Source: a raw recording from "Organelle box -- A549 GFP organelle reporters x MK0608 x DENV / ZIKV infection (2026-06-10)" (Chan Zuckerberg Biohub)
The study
Live A549 human lung adenocarcinoma cells, each well carrying one GFP organelle marker and one mCherry virus reporter, are imaged with or without dengue or Zika virus and with MK-0608 (an inhibitor of viral genome replication) or its solvent DMSO.

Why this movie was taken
It is one of 16 fields of Zika-infected, DMSO-treated cells (well C4). Related movies show infected cells with 30 µM MK-0608 and uninfected cells with either treatment. Fields of one well may overlap and are not independent replicates. Top left: GFP-SEC61B (endoplasmic reticulum), maximum projection that may not span the whole cell depth. Top right: label-free phase, one plane. Bottom left: mCherry pAL17, a Zika translocation sensor; from general knowledge, such sensors are anchored in the endoplasmic reticulum and released to the nucleus when cut by the viral protease. Bottom right: merge, GFP green, mCherry magenta. Spinning-disk confocal; 0.352 µm per pixel; four frames at 0, 6, 12 and 18 h after the first. Filming began a few hours after virus addition; exact delay and dose are not given. Display is gamma 0.7 with fixed contrast; bright parts can saturate. Bleaching, drift and focus are uncorrected. Cells can move, divide or detach unseen between frames.

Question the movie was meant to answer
In Zika-exposed cells without antiviral, do the sensor's location and the endoplasmic reticulum's appearance change over 18 h, and if so, in which cells and when?

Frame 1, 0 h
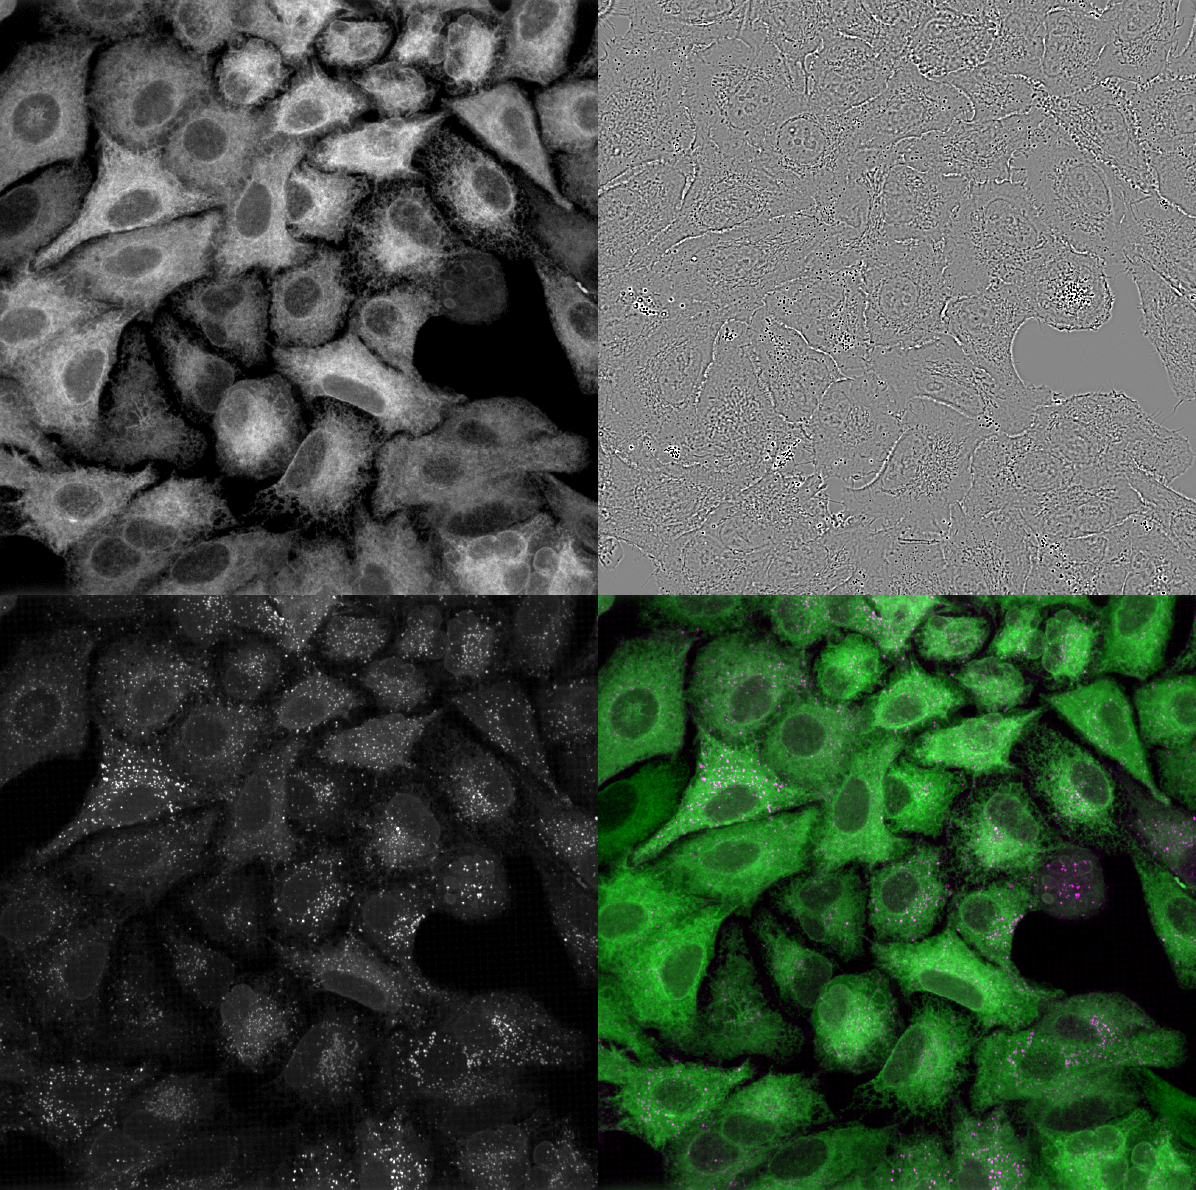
These A549 cells form a nearly confluent epithelial sheet in which each cell's endoplasmic reticulum (ER) is one continuous membrane system, running from the nuclear envelope through dense perinuclear sheets to peripheral tubules. SEC61B belongs to the translocon, the channel through which new proteins enter that membrane. Zika depends on this machinery: in other work, its polyprotein is made at the ER, cut by the NS2B-NS3 protease, and its RNA is copied in pockets of remodelled ER. The sensor turns protease activity into a change of place, since cutting should free mCherry to enter the nucleus. With only DMSO present, replication is not drug-blocked.

At this first time point, no cell shows clear sensor release. Nuclei are dim, no brighter than in an uninfected DMSO well at the same time, while mCherry lies in faint reticular signal, some nuclear rims and many cytoplasmic puncta. The puncta are probably lysosomes holding degradation-resistant mCherry, and need not be viral. SEC61B outlines nuclei and fine peripheral networks in most cells, with expression varying from cell to cell. A few nuclei are already lobed or clustered, as some are in uninfected wells, so that shape alone does not mark infection. One rounded cell has ER massed beside its nucleus, and a granular, SEC61B-poor cell borders the gap; either could be stressed, infected or simply variable. Infection is therefore not excluded: protease may still be too scarce to detect.

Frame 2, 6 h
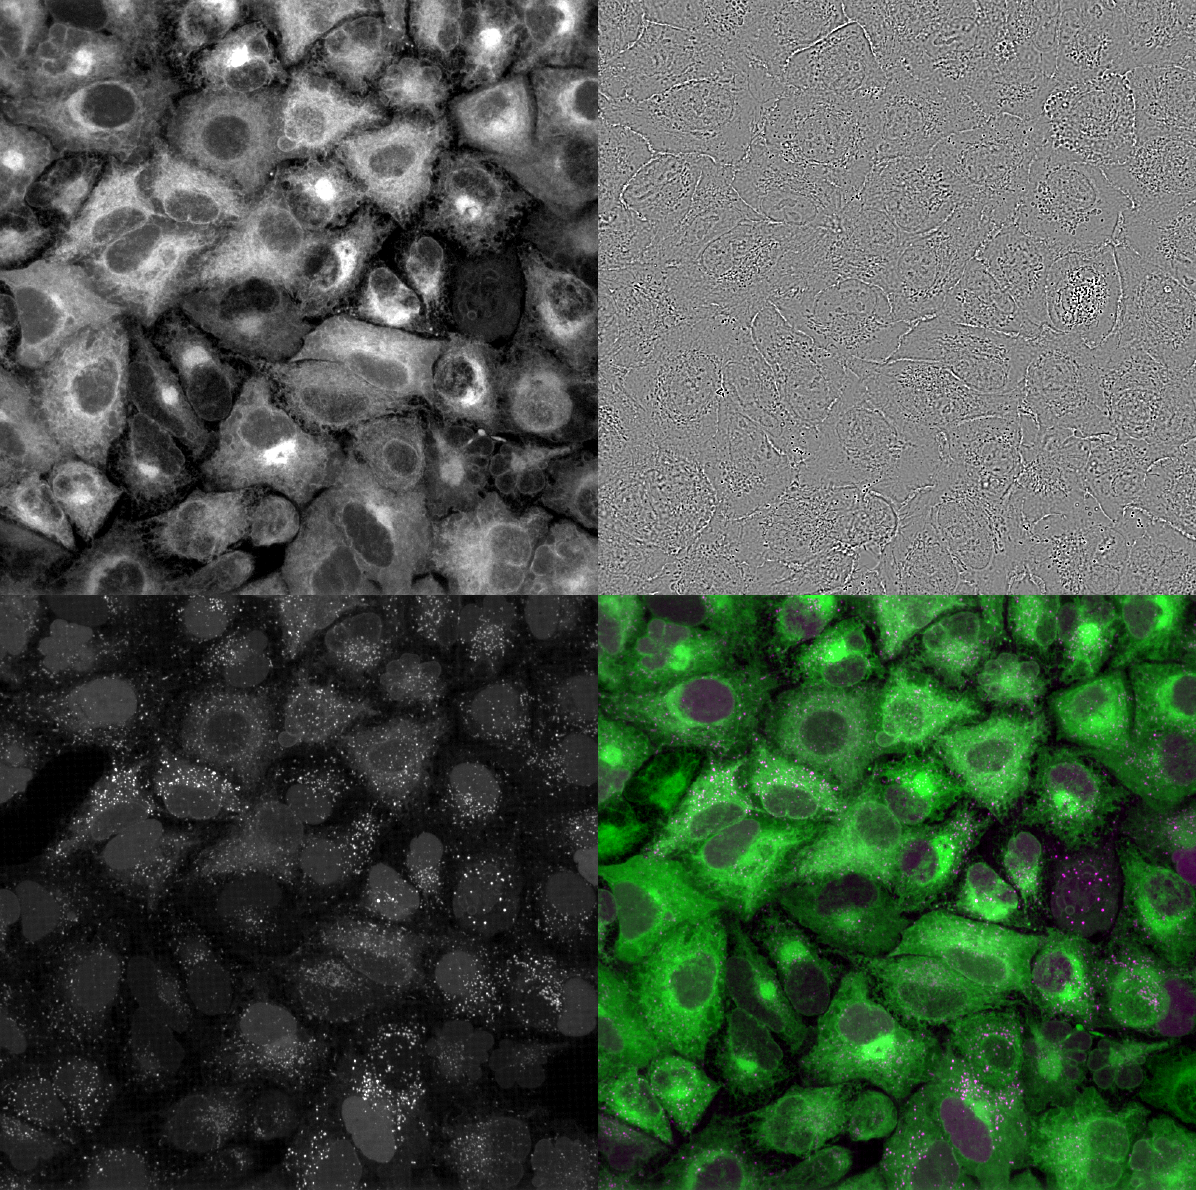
Zika protease has probably become active in many of these cells, since the sensor has left the ER. mCherry now fills numerous nuclei that were dim at 0 h, as expected if NS2B-NS3 cuts the anchor and frees it; sampled nuclei are about 1.7 times brighter than before, while nuclei of an uninfected DMSO well do not brighten. Neighbours with dark nuclei and reticular mCherry show the response is cell by cell, probably reflecting differences in virus entry, replication timing or sensor level.

The ER has reorganised too: many cells gather SEC61B into a dense mass beside an often indented nucleus, while thin tubules persist outside it. In other work, Zika gathers host ER into perinuclear replication compartments of 50 to 300 µm² that contain viral proteins and double-stranded RNA (PMC10754076). One bright mass here, below the centre, covers about 90 µm², which fits, though nothing in this movie labels the virus itself. Several massed cells have mCherry-filled nuclei, but some have little nuclear signal and some positive nuclei lack a compact mass, so the order is unresolved.

Cells have also moved and covered the gap, making individual tracing uncertain. Lobed nuclei, already present at 0 h, now include some set like petals around an ER mass. The growing mass could be folding them, but earlier faulty division could give the same shape.

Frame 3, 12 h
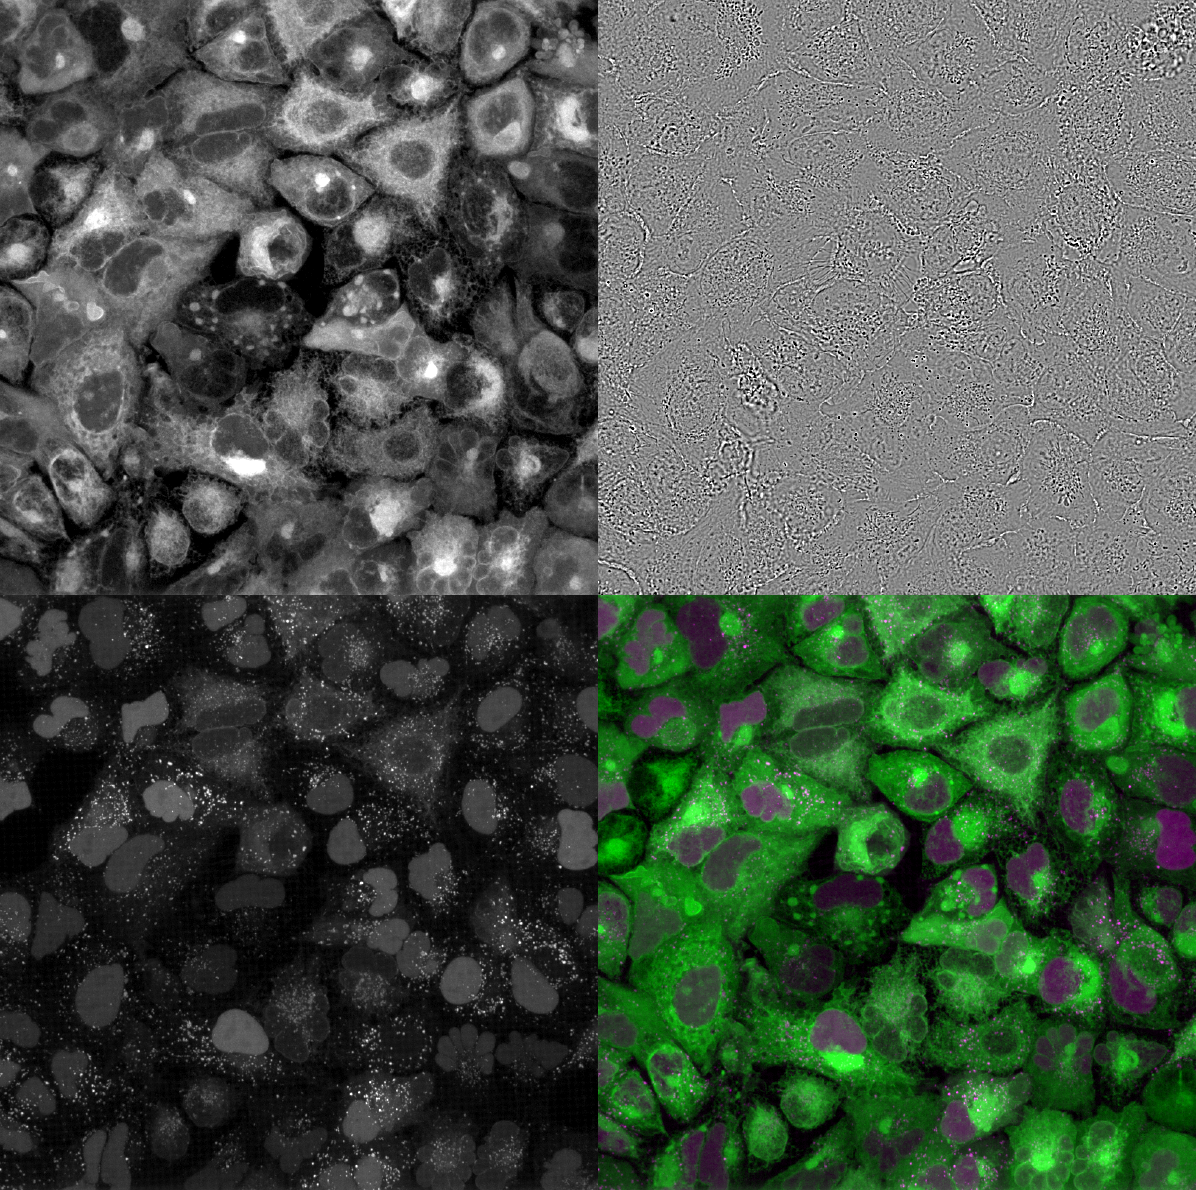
Zika protease activity has probably spread and accumulated: more nuclei now hold mCherry, and many are brighter than at 6 h. Released sensor should build up there as cutting continues. In one cell that can probably be followed below the centre, nuclear mCherry has about doubled, while the SEC61B mass stays near 90 µm² and looks more compact; its brightness saturates, so any gain in density is uncertain. A triangular neighbour higher in the sheet keeps reticular mCherry, a nucleus dimmer than its cytoplasm and an evenly spread ER. So does one of two abutting cells beyond it, where mCherry marks the nuclear rim. These contrasts fit a link between protease activity and ER compaction, though not their order.

ER remodelling also takes new forms. Two cells near the centre now carry many separate round SEC61B bodies, perhaps compacted membrane or clumped marker protein. At one cell edge SEC61B forms a few larger bodies with bright rims, the biggest nearly 6 µm across; these could be swollen ER, stacked membrane or ER-containing blebs. Lobed nuclei still surround central ER masses like petals, so membrane or cytoskeletal forces may be deforming them, though faulty division remains possible.

Some cells have rounded, and a gap has opened near the centre, where thin retraction fibres still tie one rounded cell to the dish. That cell's nucleus remains dim, so rounding need not follow sensor release. At the margin of the field, a coarse, blebbed cell with grape-like SEC61B clusters is probably dying, though no death marker confirms it.

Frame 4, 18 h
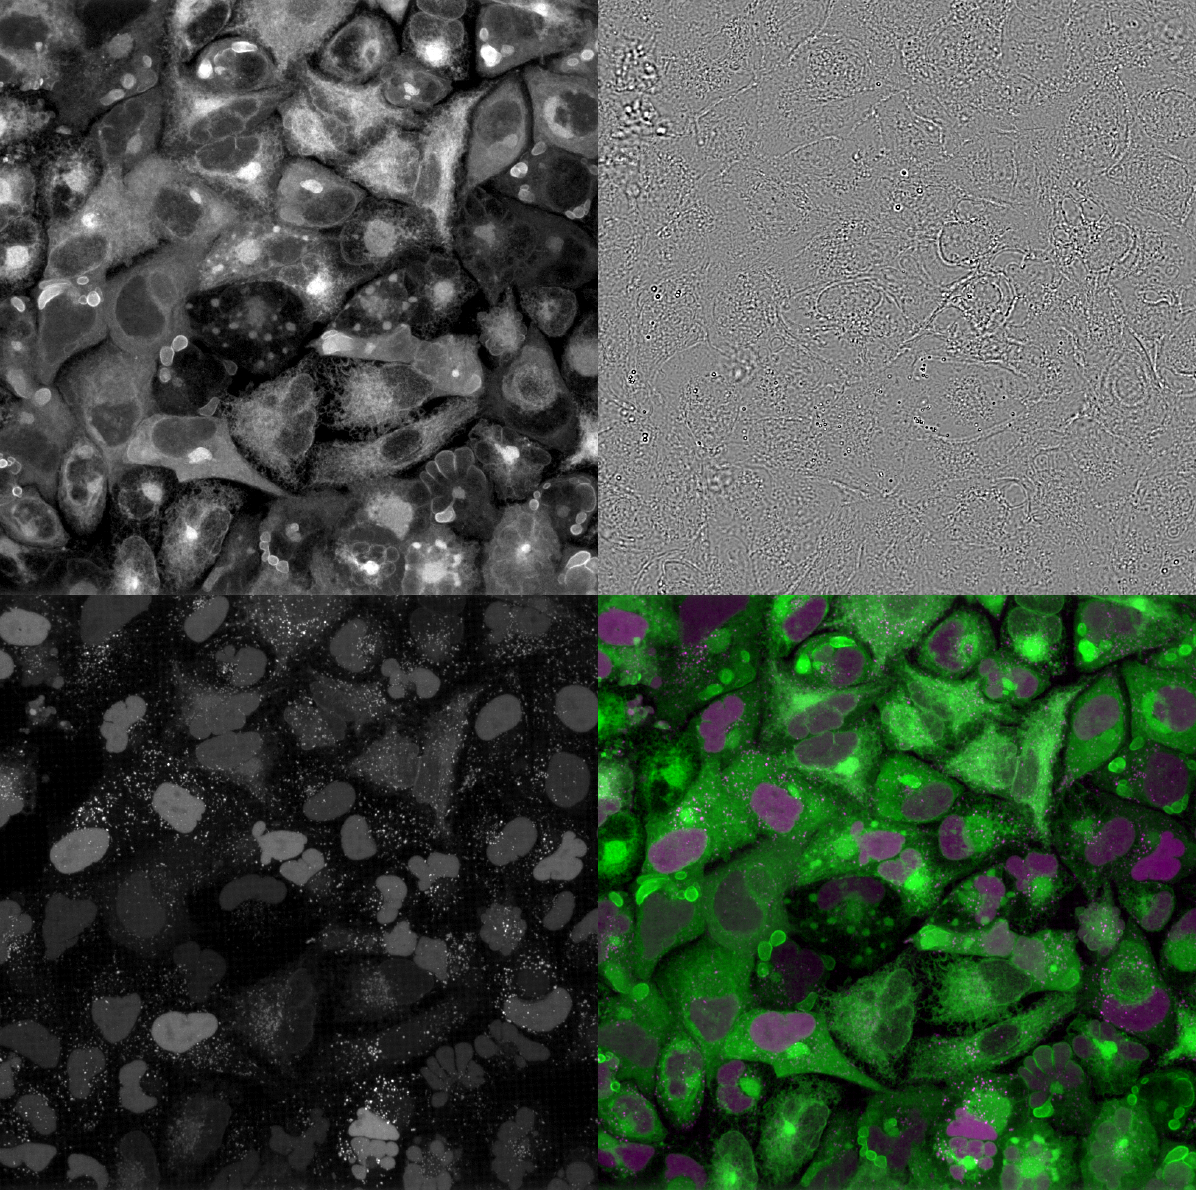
Zika protease activity has probably continued, but unevenly. Several nuclei hold more mCherry than before, including that of the cell probably followed below the centre. That cell's SEC61B mass has shrunk to about a third of its 12 h area and its surrounding ER looks smoother, so ER compaction is not a steady one-way process and need not track sensor release. New cells have also joined. Two abutting cells that had reticular mCherry and dim nuclei at 12 h now have filled nuclei, and one has gained a compact SEC61B mass, so release and compaction can both appear within the same six hours. The other's nucleus is also more deeply lobed, which suggests folding. Cells in the triangular neighbour's area still have reticular mCherry, nuclei no brighter than their cytoplasm and spread ER; they may be uninfected, infected later or low in protease.

Bright-rimmed, rounded SEC61B bodies, few at 12 h, are now widespread, many about 5 µm across and some in chains at cell edges. They could be swollen ER, stacked membrane whorls or ER-containing blebs. In other work Zika causes ER-derived vacuoles that precede a paraptosis-like death (reviewed in PMC6971992), but this contrast cannot identify these bodies. The very SEC61B-poor cell near the centre keeps its scattered solid bodies, and one flower-like nucleus has sharper lobes around a small ER mass.

Cells have closed much of the central gap, so the sheet largely survives. At one margin of the field, however, cells have broken into clusters of blebs holding mCherry, probably dying cells lifting off. Uninfected cells with DMSO, in another well, show neither filled nuclei nor compact ER masses at this time, which supports a viral cause.

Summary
Zika makes its proteins at the ER, where its NS2B-NS3 protease cuts them; in this system, the same protease should cut the ER-anchored sensor and free mCherry to enter the nucleus. At 0 h the sensor was reticular and punctate, nuclei were dim, and SEC61B spread as a network through most cells. By 6 h many nuclei held mCherry, and many cells had gathered SEC61B into a dense mass beside an often indented or lobed nucleus. By 12 h more nuclei were filled, many more strongly; some cells carried separate round SEC61B bodies, and the first bright-rimmed ones had appeared. By 18 h several nuclei were brighter still, bright-rimmed bodies were widespread, some in chains, and late cells had released their sensor. One probably followed cell gained nuclear sensor throughout, yet its ER mass held its size from 6 to 12 h and then shrank to about a third. Some neighbours kept reticular sensor and spread ER. A few blebbed, probably dying cells lay at the margins of the field at 12 and 18 h, but the sheet largely persisted.

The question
Largely answered for timing, less so for order. Both the sensor and the ER change clearly in many cells between 0 and 6 h: sampled nuclei are about 1.7 times brighter at 6 h and 2.2 to 2.3 times at 12 and 18 h. The response is uneven: cells around the triangular neighbour stay largely reticular. Sensor release and compact ER often coincide, and one late cell gained both between 12 and 18 h, but either can occur without the other. Six-hour gaps and cell movement hide their order and make most individual histories uncertain. Uninfected DMSO fields show no nuclear filling or compact ER masses through 18 h, and an infected MK-0608 field shows clear release only from 12 h, in fewer cells. This supports Zika replication as the cause, but each comparison rests on one well.

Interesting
1. Several nuclei become lobed, some like petals around a central ER mass. A few are lobed at 0 h and in uninfected wells, so the shape is not specific to infection, but one nucleus grew more lobed from 12 to 18 h as its sensor was released. Microtubule- or membrane-driven forces could fold them, or faulty division could produce them. The shape is clear; the cause is not. Frequent imaging with DNA, lamin and tubulin labels, plus microtubule disruption, would separate these.

2. Bright-rimmed SEC61B bodies, many about 5 µm across, are few at 12 h and conspicuous at 18 h, some at cell edges. They could be ER vacuoles, membrane whorls or ER-containing blebs. Their presence is fairly certain, their identity low-confidence. Correlative electron microscopy and a plasma-membrane label would identify them.

3. Cells with little sensor release persist beside strong responders. They may be uninfected, infected later, or protected by interferon from neighbours; low sensor expression is less likely where reticular mCherry is plain. A neighbouring pair that switched between 12 and 18 h shows that some are simply late. The contrast is moderately certain, the cause unknown in the rest. Staining viral RNA, NS3 and an interferon-induced protein after filming, and blocking interferon signalling with a JAK inhibitor, would test this.

